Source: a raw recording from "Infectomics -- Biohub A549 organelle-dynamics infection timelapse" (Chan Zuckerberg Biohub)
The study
Live A549 human lung adenocarcinoma cells carrying fluorescent reporters are imaged over time on Mantis, a combined label-free and light-sheet microscope, to follow organelles and cell structures during infection. With this marker there are 30 Zika virus fields (MOI 5, five wells) and 6 uninfected fields (one well).

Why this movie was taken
It is one Zika field (MOI 5, well B5) of that collection, not chosen for what it shows, so it may be uneventful. Left panel: fluorescence; green = G3BP1, a cytosolic protein that gathers in stress granules; magenta = pAL17, a viral infection reporter. From general knowledge, not the record, such sensors are anchored in the endoplasmic reticulum and move into the nucleus once the viral protease cuts them. Right panel: label-free phase, same field, one plane. 55 frames, 30 min apart, 3 to 30 h after infection (taking the archive's 'hours post perturbation' as the first frame); 0.227 µm per pixel. Fluorescence is a projection that may not span the cells' whole depth, shown at gamma 0.7 with fixed contrast; the brightest parts can saturate. Bleaching, drift and focus are uncorrected. Fields of one well can overlap.

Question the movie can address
How do the distributions of G3BP1 and the infection reporter, and the cells' appearance, behave over time after Zika virus is added?

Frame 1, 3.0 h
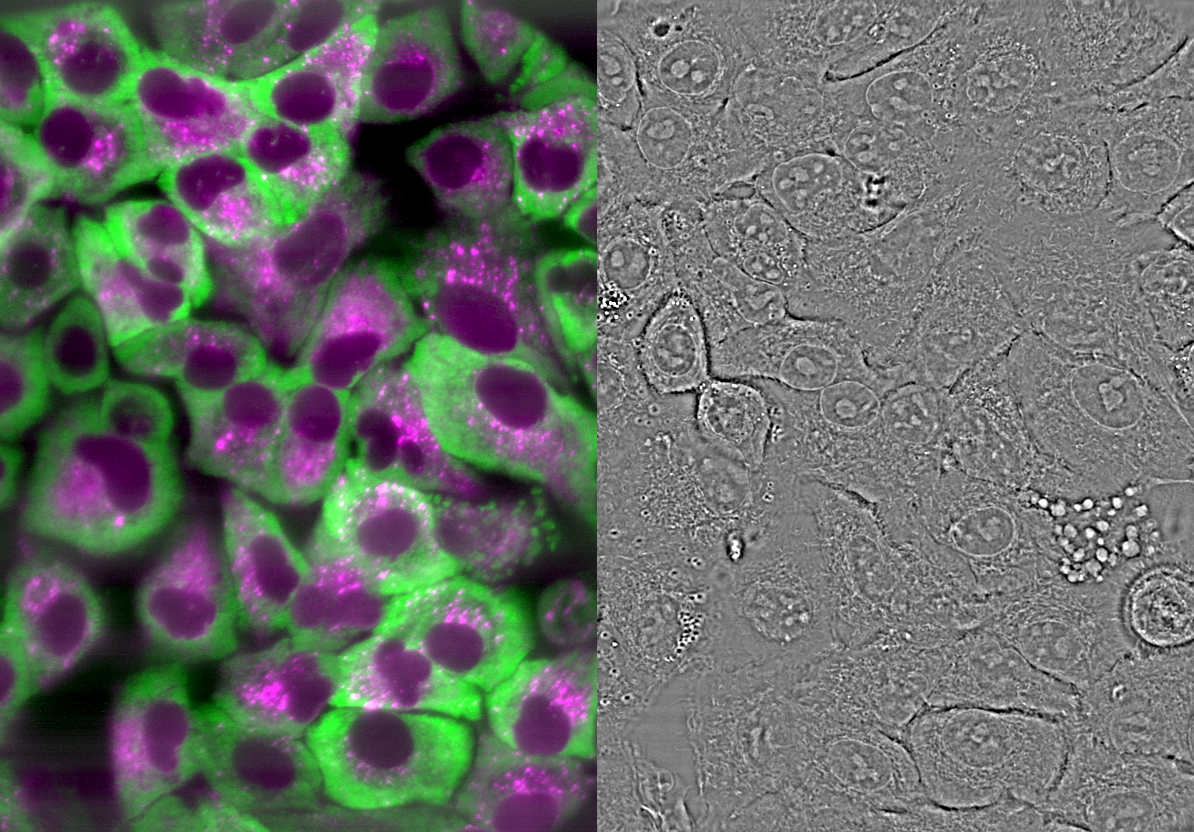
These A549 lung epithelial cells form a nearly confluent sheet, and at 3 h they look largely unstressed, with no clear sign of viral protease activity. G3BP1 is an RNA-binding protein that normally stays dissolved in the cytosol. When translation initiation stalls and free mRNA accumulates, it condenses with that mRNA into stress granules. Here it fills the cytoplasm smoothly and is excluded from nuclei, without obvious granules; its level differs greatly between neighbours, probably through unequal transgene expression.

The pAL17 reporter sits mostly beside the nucleus, as a haze consistent with ER plus bright puncta that may be reporter aggregates or lysosomes. Nuclei carry only a weak, even signal, a baseline against which later import can be judged. Zika is a positive-strand RNA virus that is translated and replicated at ER membranes, so by this time incoming genomes have probably only begun making NS2B-NS3 protease. In other studies Zika and related flaviviruses limit stress-granule assembly (PMC6613768), so granules need not appear even in infected cells.

In phase, most cells are flat with intact nuclei and distinct nucleoli. One cell at the right is covered in round blebs, some filled with G3BP1, yet its cytoplasm and dim nucleus are still outlined in fluorescence, so it may be blebbing rather than dying. Its rounded neighbour has a dark bar across it that excludes both proteins, probably a chromosome plate in mitosis. This early, neither can be attributed to the virus.

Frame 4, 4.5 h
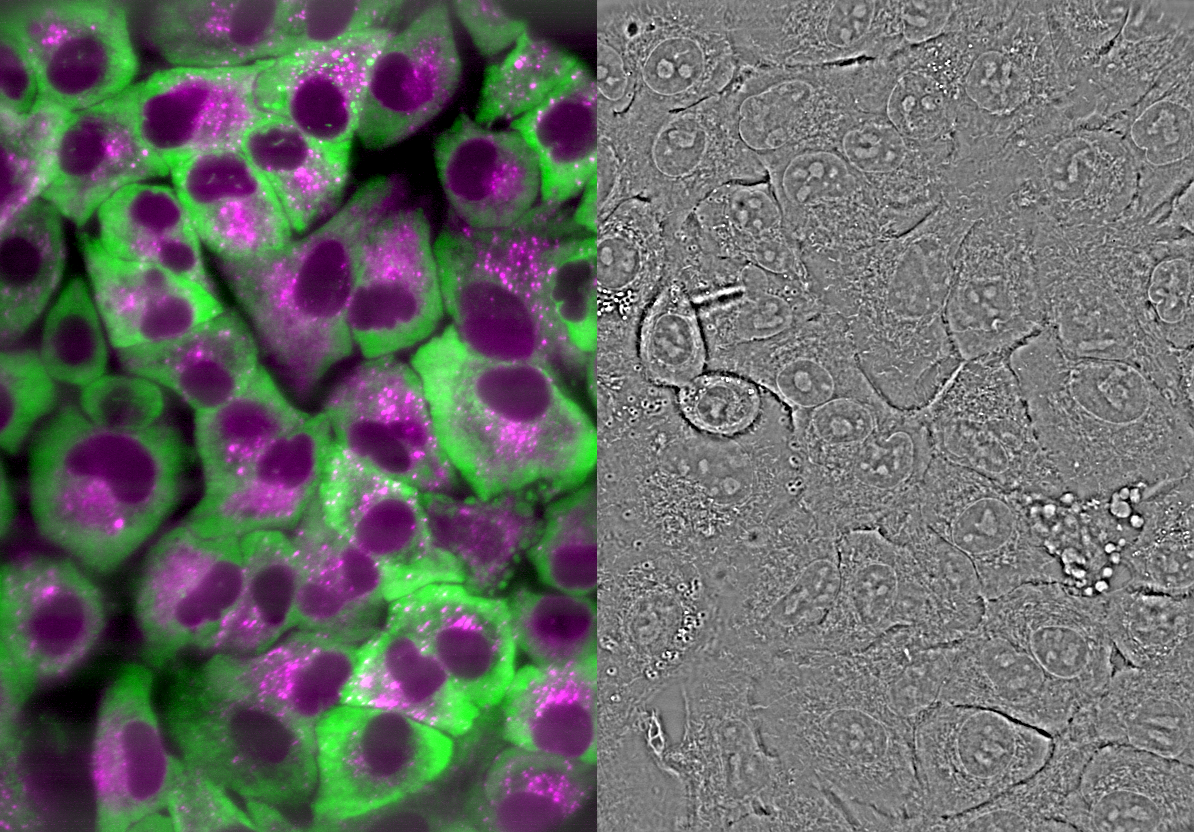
Over this interval the monolayer mainly carries on normal cell turnover and movement, with no sign yet of a viral response. The rounded cell beside the blebbing one has divided: by 3.5 h two adjacent cells occupy its place, and by 4.5 h both have spread and show nuclei. Its rounding was mitotic, so this cell at least still cycles after virus was added. The blebbing cell keeps its blebs in every frame, arranged in a smaller, more angular outline by 4.5 h, with G3BP1-filled protrusions still around its margin and a nucleus and reporter-filled cytoplasm beneath them. It has not lost its contents, so persistent cortical blebbing fits better than breakdown, although early death is not excluded. Elsewhere cells shift and reshape against their neighbours.

The reporter remains perinuclear and punctate, and nuclei stay as weak as at 3 h, so protease activity is still undetectable. G3BP1 stays diffuse in most cells. A few show small bright dots, but many overlap reporter puncta and some were present at 3 h, so lysosomes or aggregates are as likely as stress granules.

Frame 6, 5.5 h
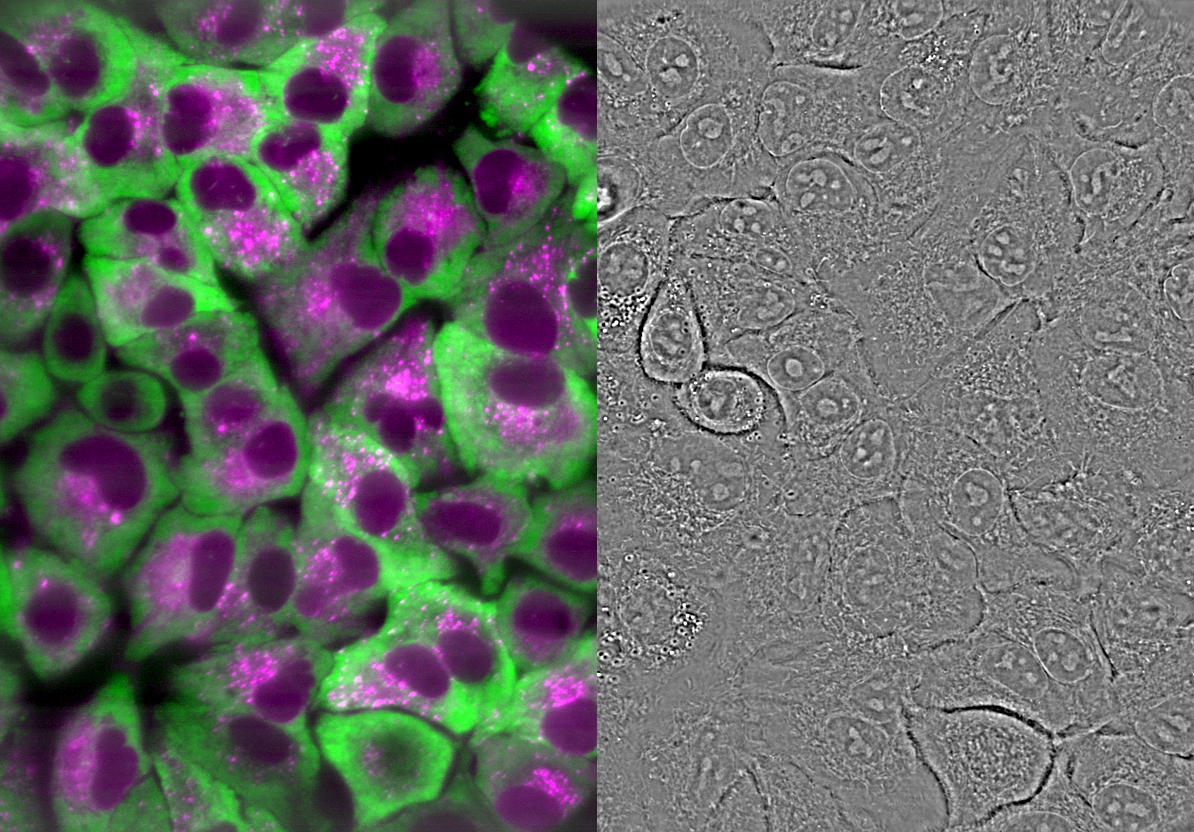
One cell at the lower edge of the field is probably entering mitosis, showing again that these cells can still cycle after virus was added. Between 5.0 and 5.5 h the strongly G3BP1-expressing cell loses its nuclear outline and nucleoli in phase, its interior turns granular, and G3BP1 spreads into the space it had been excluded from. That fits nuclear envelope breakdown, which lets cytosolic proteins mix with the nucleoplasm; division, or death, should settle it.

The blebbing cell at the right smooths out by 5.0 h and stays spread at 5.5 h, with a clear nucleus and nucleoli, so its blebs were reversible protrusions of a living cell. Blebs form when actomyosin pressure pushes membrane off its cortex, and they retract when a new cortex reassembles beneath. In the middle of the sheet, one cell slides along its neighbour as the gaps around them change.

Reporter remains perinuclear with weak nuclei, and G3BP1 forms no convincing new granules, so there is still no visible protease activity or stress response.

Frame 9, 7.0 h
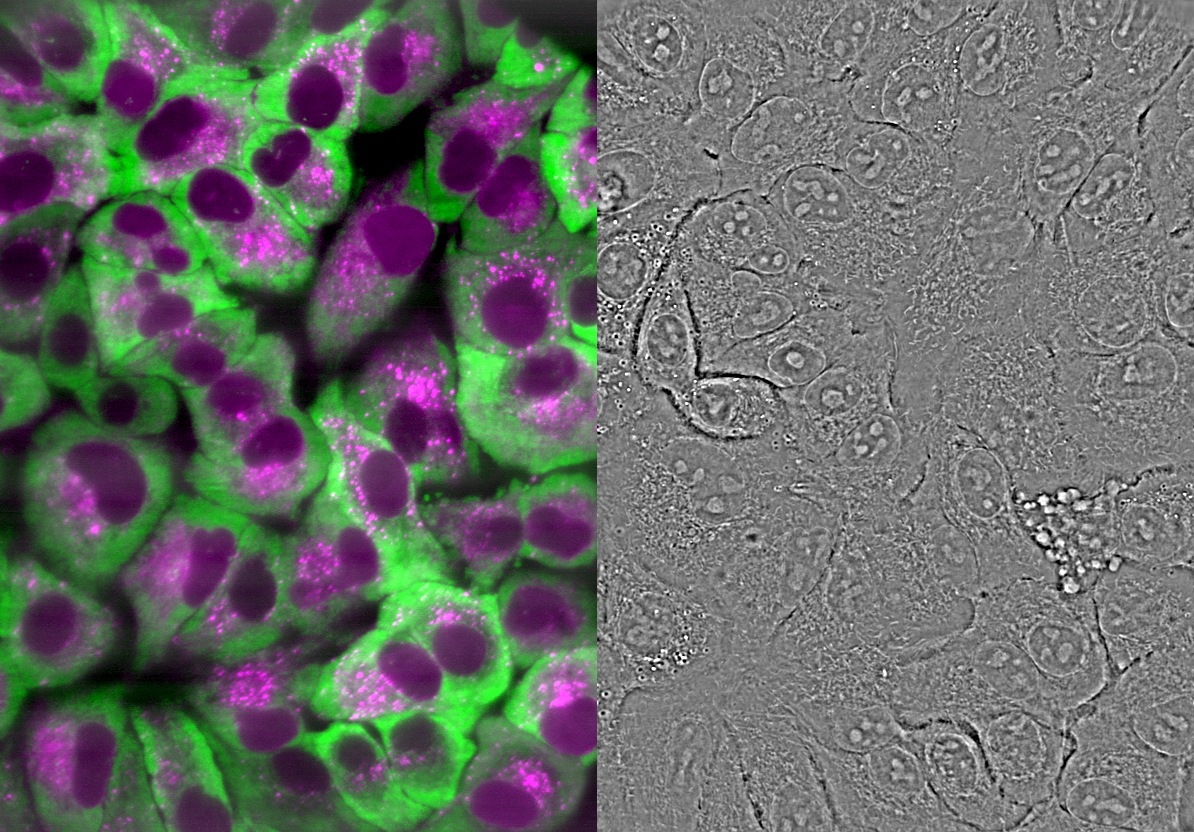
The cell suspected of entering mitosis has divided, confirming that nuclear envelope breakdown, not death, let G3BP1 mix with its nucleoplasm. Two rounded daughters stand side by side at 6.0 h. By 6.5 h they flatten and G3BP1 is excluded from re-forming nuclei, and by 7.0 h both have spread.

The cell toward the right of the sheet that blebbed from 3.0 to 4.5 h blebs again, reversibly. At 6.0 h its margin breaks into round protrusions, some filled with G3BP1; at 6.5 h it is smooth and spread, and at 7.0 h it blebs anew. This probably reflects bursts of actomyosin contraction detaching membrane from its cortex, then re-anchoring it. Repeated recovery argues against terminal apoptosis.

In the middle, the large cell narrows as its nucleus and a neighbour shift. Its nuclear reporter looks slightly brighter, but shape or thickness could explain that. No convincing protease-driven import or stress granules appear.

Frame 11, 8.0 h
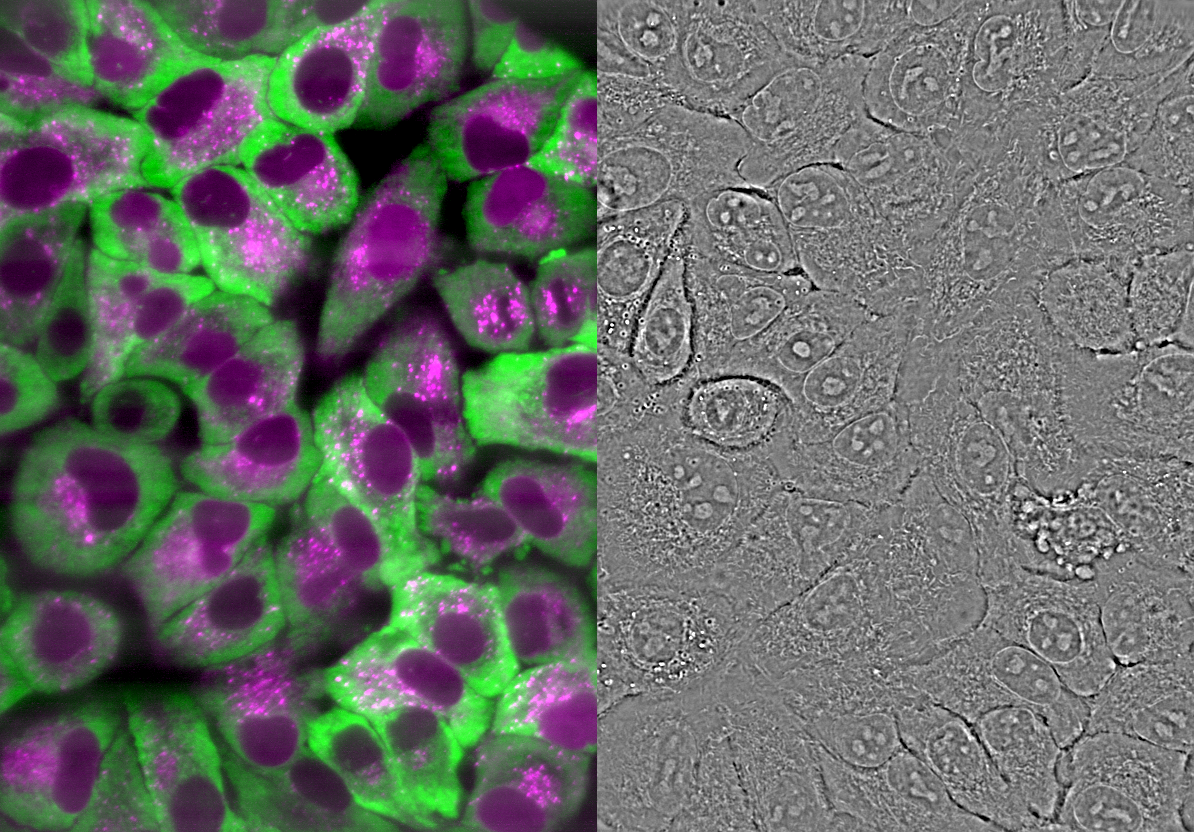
A third cell divides during this interval, so at least some cells in the sheet still complete mitosis about 8 h after virus addition. On the right of the sheet, a cell with an intact nucleus at 7.0 h has rounded with a dissolved nuclear outline by 7.5 h. By 8.0 h two daughters lie side by side, each with a dark bar, probably condensed chromatin excluding both proteins. The reporter puncta scatter through the mitotic cell, then gather beside the chromatin in both daughters. They outlast division and are shared out, which fits lysosomes or stable aggregates.

The blebbing cell smooths at 7.5 h and blebs again at 8.0 h. Repeated recovery further supports reversible contractility, although 30 min sampling may miss faster cycles.

On the left, a small cell that has been compact since about 4 h draws in the tip joining it to its neighbour and becomes rounder, its nucleus still visible. The nucleus of the large central cell now carries about twice the reporter it had at 4.5 h, and that of a cell at the lower right edge about half as much again; the cell above the new daughters is also somewhat brighter. Without clear loss of cytoplasmic reporter this does not establish cleavage. G3BP1 remains diffuse.

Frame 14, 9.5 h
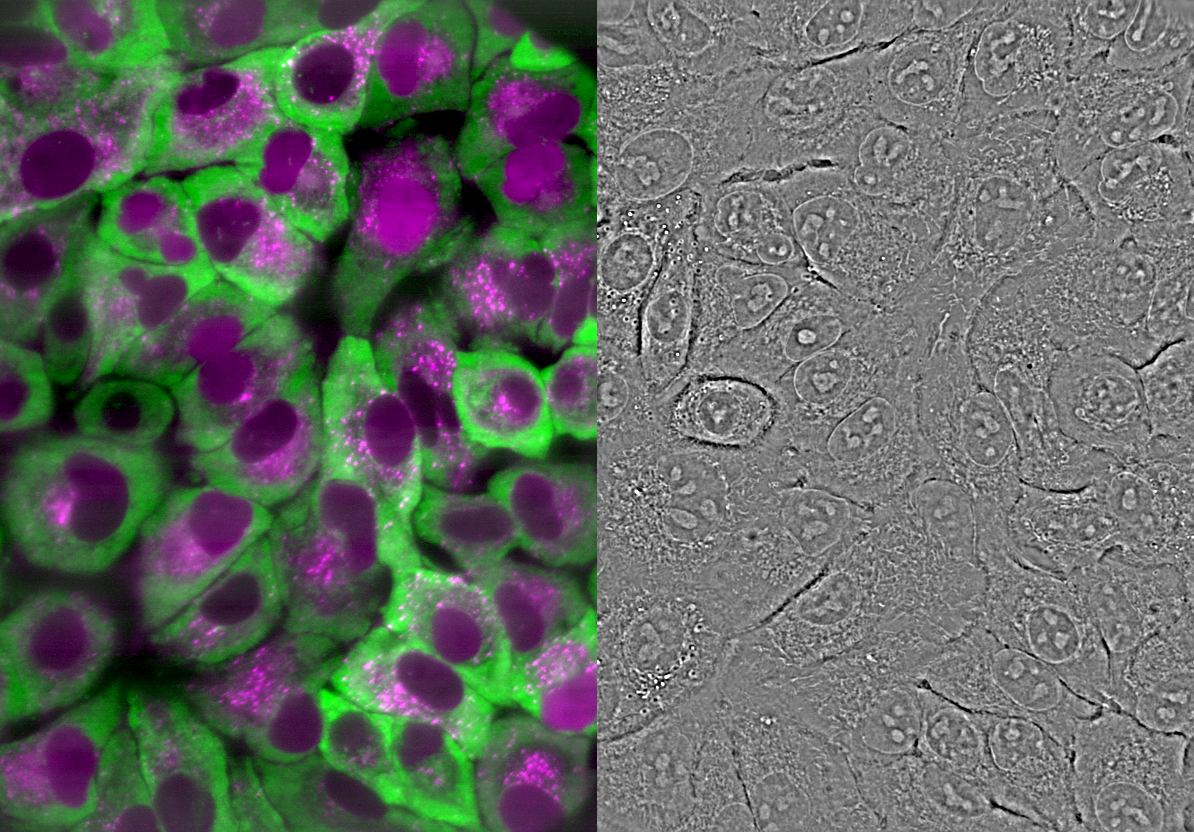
Two cells now give the best candidates for viral protease activity. In the large central cell nuclear pAL17 rises through each successive frame, to about three times its 4.5 h level, and at 9.5 h clearly exceeds its cytoplasmic haze; in a cell at the lower right edge it climbs in parallel, to about twice. If the sensor works as assumed, newly made NS2B-NS3 is cutting it from the ER, freeing the fragment for import. Most other nuclei stay dark and the field as a whole dims slightly, so a general intensity shift is not the cause, but the central cell also shortens, and a thicker nucleus could contribute there. The lower of two touching nuclei to its upper right brightens more modestly. Unequal onset would fit differences in viral entry or replication.

Division continues: the strongly G3BP1-expressing cell at the right loses its nuclear outline by 8.5 h, has split by 9.0 h, and has a re-formed nucleus in the visible daughter by 9.5 h. The earlier daughters also re-form nuclei and spread.

The blebbing cell smooths from 9.0 h. The small left cell stays rounded with an intact nucleus, making mitosis less likely. G3BP1 remains diffuse.

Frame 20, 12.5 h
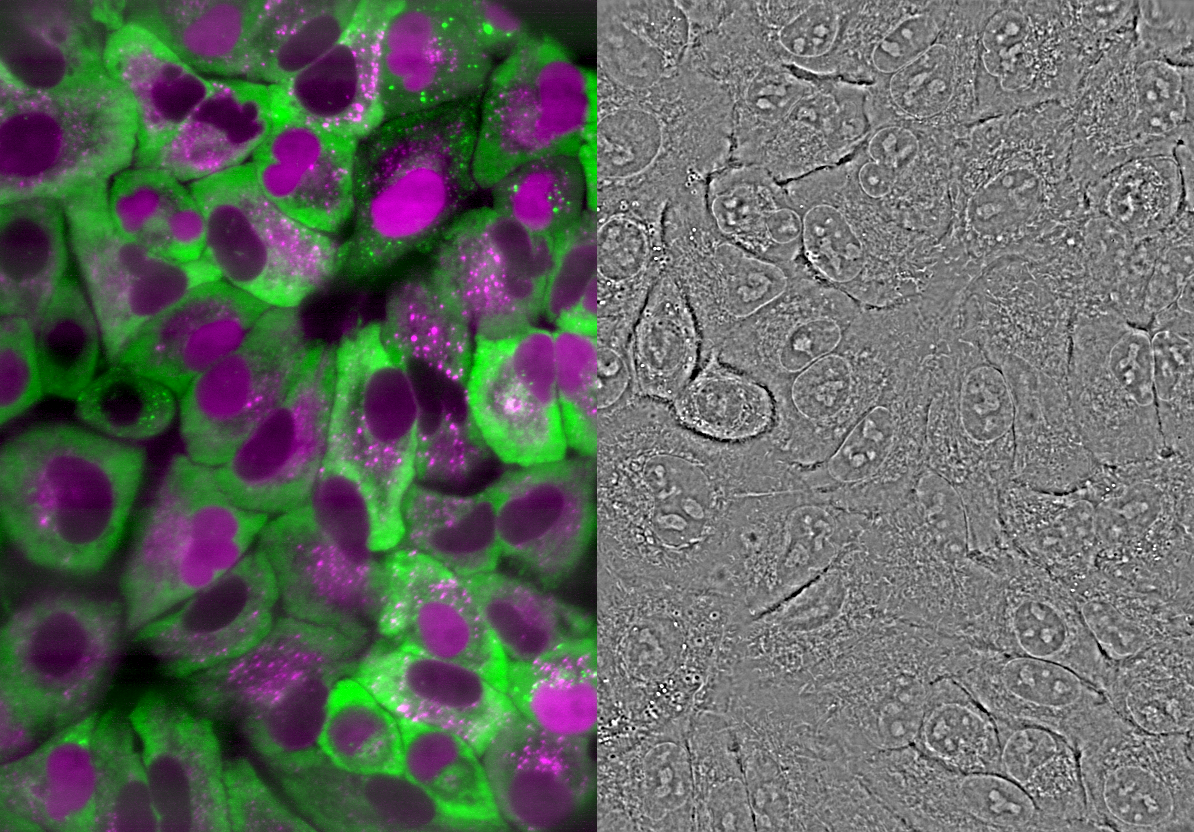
Some cells now begin a stress-granule response, mostly where the reporter suggests viral protease activity. The right-hand cell with modest import condenses G3BP1 into bright cytoplasmic granules by 10.0 h; the cell at the top follows by 10.5 h and one at the lower left by 11.0 h. These dots are new and distinct from reporter puncta. Nuclear pAL17 keeps rising in the large central cell and even more in the lower right edge cell, strengthening the cleavage interpretation, yet the central cell's fine granules become clear only at 12.5 h and the edge cell has none. Import and condensation are therefore not tightly timed. Double-stranded viral RNA probably activates PKR, the kinase that phosphorylates eIF2α in Zika-infected cells elsewhere (PMC10653888), but neither is measured here. The lower-left granules fade by 12.5 h, suggesting reversible assembly. The small rounded left cell also shows granules at 12.5 h with a dark nucleus, so other stress or undetected infection remains possible.

Most cells keep diffuse G3BP1. Another, at the upper left, rounds around a chromosome plate by 11.0 h and has divided by 11.5 h; both daughters re-form lobed nuclei. On the right, the blebbing cell roughens again at 10.0 h and around 12.0 h.

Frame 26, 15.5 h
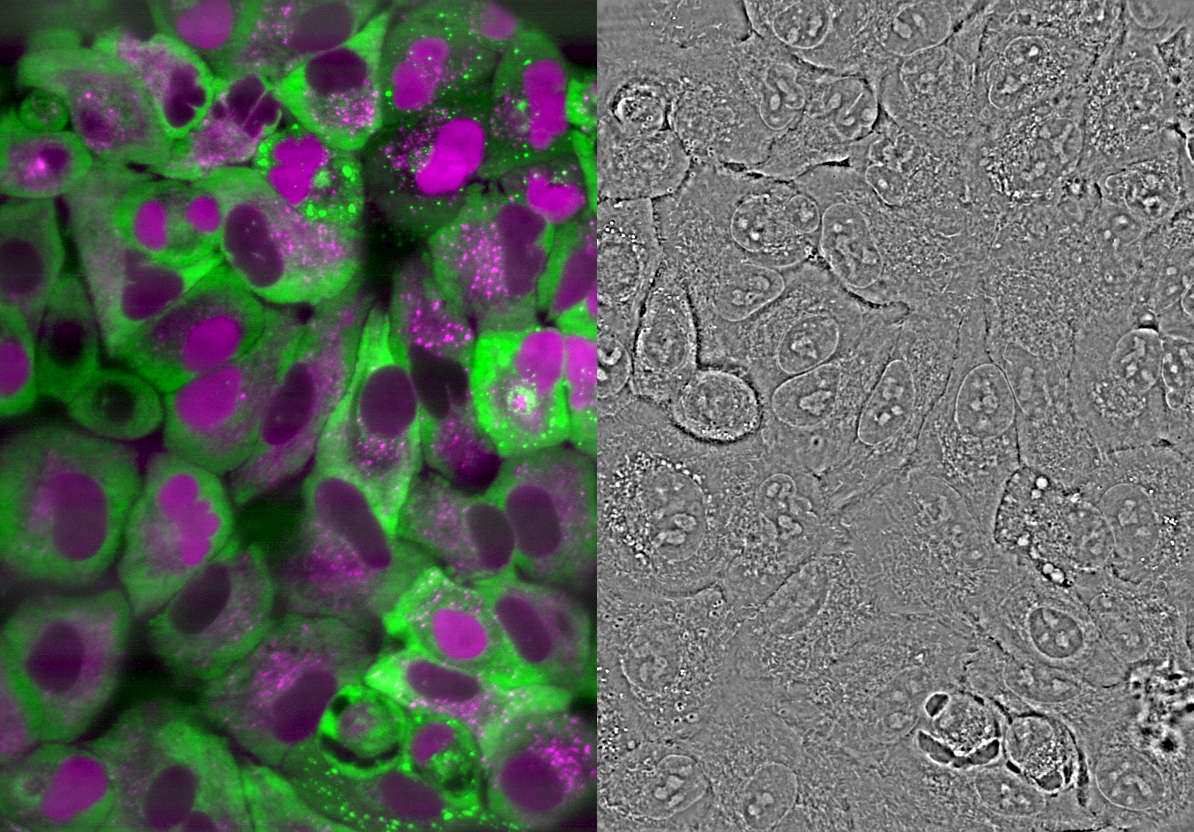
Viral protease activity and stress-granule assembly now reach more cells, and the first reporter-positive cell collapses. The upper-middle cell with a lobed, pAL17-bright nucleus had diffuse G3BP1 at 12.5 h. By 13.0 h it holds large granules that last through 15.5 h, so condensation is fast and sustained, as expected if translation initiation stalls abruptly, and it follows import. A hazy G3BP1 patch also forms beside its nucleus, possibly near remodelled, virus-replicating ER. The large central cell's granules thin to small dots, while a cell at the lower edge gains many by 15.0 h without a clear rise in nuclear reporter. The rounded left cell loses its granules by 13.0 h and its nucleus stays dark, favouring transient stress unrelated to detectable infection.

The lower right edge cell, with the brightest nucleus in the sheet, forms granules at 13.5 h, is refractile debris in phase at 14.0 h and has lost both signals by 14.5 h, suggesting membrane rupture; viral killing is likely but unproven. Nearby, the two strongly G3BP1-expressing daughters of the 6.0 h division round up around large vacuoles with at most slight import. Zika can swell ER into such vacuoles (PMC6971992), but their cause here is unresolved.

